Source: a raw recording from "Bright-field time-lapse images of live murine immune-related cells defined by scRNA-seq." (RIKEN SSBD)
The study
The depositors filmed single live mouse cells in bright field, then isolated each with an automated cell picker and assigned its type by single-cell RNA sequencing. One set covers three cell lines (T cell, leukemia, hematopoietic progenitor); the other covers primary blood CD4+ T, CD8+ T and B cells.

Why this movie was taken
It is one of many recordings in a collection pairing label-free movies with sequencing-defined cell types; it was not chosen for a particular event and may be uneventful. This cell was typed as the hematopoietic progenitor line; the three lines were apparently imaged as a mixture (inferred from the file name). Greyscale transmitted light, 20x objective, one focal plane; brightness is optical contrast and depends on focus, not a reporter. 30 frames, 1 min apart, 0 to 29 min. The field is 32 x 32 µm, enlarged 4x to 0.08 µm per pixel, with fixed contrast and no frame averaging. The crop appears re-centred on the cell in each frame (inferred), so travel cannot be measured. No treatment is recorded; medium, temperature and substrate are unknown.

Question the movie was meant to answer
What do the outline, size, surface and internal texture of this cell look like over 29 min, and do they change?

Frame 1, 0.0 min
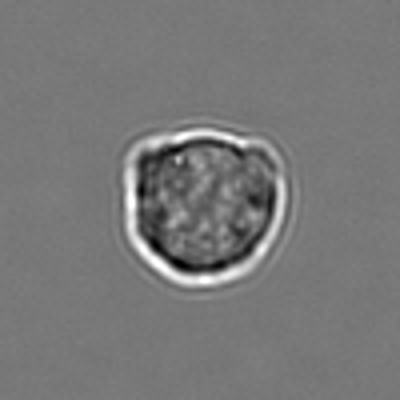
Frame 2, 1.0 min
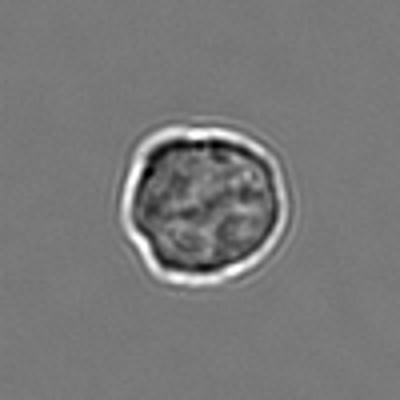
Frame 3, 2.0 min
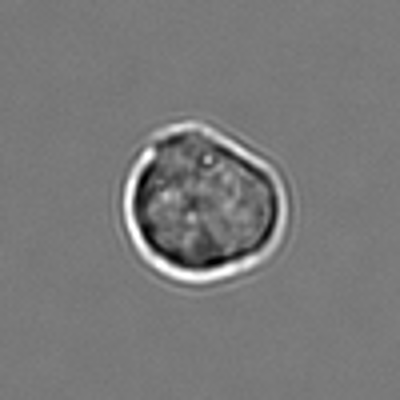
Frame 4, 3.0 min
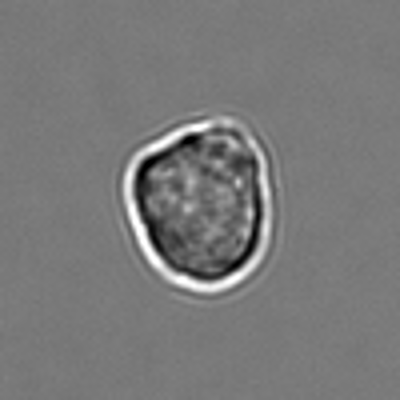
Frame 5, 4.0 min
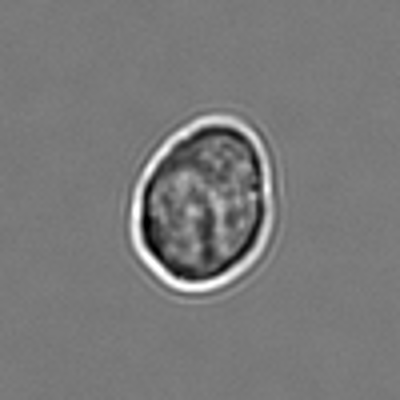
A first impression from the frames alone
The rim asymmetry keeps its direction within each cell and reverses between the two cells, despite apparent tumbling. Seen: in most frames of the first cell the border is thick and bright on the lower to lower-left side and thinner on the upper to right side. In most frames of the second cell the thick border lies on the upper to right side and the thin border on the left or lower-left, most strongly at 26-28 min. Outline and texture change nearly every minute, yet this asymmetry does not turn with them. The notes read thin borders one frame at a time as bleb, ruffle or tilt. Inference: part of the thinning may be position-dependent or oblique illumination. Faint background marks shift up and left by roughly 22 µm between 22 and 23 min in the cell-centred crop, so the cell travels down and right over the camera field. The thick rim would then face forward early and backward late, as expected if it always faces the optical axis while the cell crosses the field. A cell lying on the opposite side of focus could also reverse the asymmetry. A biological alternative is a stable front-rear difference in cortex or thickness. In either case, a thin border alone is weak evidence for a bleb.

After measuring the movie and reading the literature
Reversing bright rim is probably a stitched-image artefact
The cell's bright edge stays mostly on one side and then flips, most likely because one drifting cell crosses a blended join between two microscope image tiles and ends up on the opposite side of a tile centre, rather than because a second cell appears or the cell has a front and a back.

What could not be tested comes first: there are no uncropped fields, beads or tile maps, so the tile layout is inferred and the optical cause is open.

This round, restless progenitor has a bright halo that is thicker on the lower left in frames 1-10 (232°, R=0.89) and on the upper right in frames 14-30 (42°, R=0.90). The direction also turns slowly within each half, so 'keeps its direction' is approximate.

The apparent pair of cells is very probably one cell (1 of 1 switch). A fixed background pattern reveals travel hidden by the centred crop: a median 19 µm/min to the lower right in 26 of 29 steps, more like passive transport than crawling (inference). In frames 11-14, and in no other frame, background noise falls, to 0.72 at its lowest, and the quiet side sweeps vertically. Averaging two images does this. Meanwhile one outline fades as the other strengthens, offset by about half a one-minute step near the line of travel. No co-drifting partner is seen outside these frames. So the processing of the raw data, blending overlapping tiles taken about half a minute apart, could have produced the 'switch' and the reversal; the re-centred crop then hid the travel.

The rim direction fits less securely. A two-tile rule, thick side away from the tile centre, gives 16° rms (20° when constrained; 100 of 100 shuffles beaten), against 27° for two constants and 80° for one centre. The rim opposes the background gradient in 21 of 27 frames. Against it, the gradient relation does not generalise to the other movies, asymmetry does not grow with distance from the modelled centres and instead follows focus (rho -0.70), and the image entering the new tile is nearly symmetric.

Replication is partial. Plate10_12 shows the seam noise signature along its top (13 of 30 frames; 0 of 120 in the other four movies) and its rim points up, as the rule predicts, but this was noticed afterwards. Plate5_17 rotates with position weakly. No other movie shows a reversal (0 of 5).

The first reader's optical idea was right in kind; the second cell, the single axis and the forward-then-backward rim were not. The record does not mention stitching, no source paper was found, and blended overlaps are standard practice (MIST). For this movie, a thin rim is weak evidence of a bleb, and a cell swap need not be assumed.

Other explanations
1) Two different cells with opposite rims (first reader): needs a second cell co-drifting within about 11 µm that is unseen before frame 10 and a first cell unseen after frame 14, and does not explain the noise drop. About 5%. 2) Opposite sides of focus: both halves have a bright outer and dark inner ring, so the sign does not flip. Focus does modulate strength (rho -0.70). As main cause of direction, about 7%. 3) Lasting biological front-rear or thickness asymmetry: would have to flip at the seam. About 6%. 4) Travel-facing rim, forward then backward: rejected as stated; the rim is within 30° of perpendicular to travel in 16 of 25 frames with a usable step, on opposite sides in the two halves. 5) Meniscus refraction: could add a lab-fixed tilt, cannot alone flip at a seam. About 5%, alone or with others.

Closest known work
Nearest opened: PMC5504007 (MIST; passages read). Same: linear or non-linear blending in tile overlaps. Different: those passages do not report a drifting cell imaged twice or a rim flip. Left as new: only this case, as a data-quality note. PMC11831467 (passages read): oblique bright-field illumination shifts defocused features sideways and tilts the point spread function; deliberate, not about cell rims. PMC10082838 (opened, search words not found; abstract read) and PMC11972447 (abstract only): meniscus refraction spoils phase contrast; position-dependent, different contrast mode. PMC11990085 and PMC5472168 (abstracts only): shading in tiled or microscope images; intensity, not edges.

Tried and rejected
Single optical centre (rms 80-83°). Change of focus sign. Rim facing travel. First background correlation with a large minimum overlap gave many false steps; a smaller overlap gave consistent ones, and several but not all two-frame lags closed. Steps 10-11, 11-12 and 12-13 were interpolated. Amplitude against distance from tile centre: no relation. Background gradient as a general predictor of rim direction: fails outside the main movie. Radial fit in plate10_12: uninformative (p=0.27). Grey levels were not compared between movies because contrast is scaled per movie. An earlier statement of mine that no other movie shows a seam was wrong: a check finds its noise signature in plate10_12.

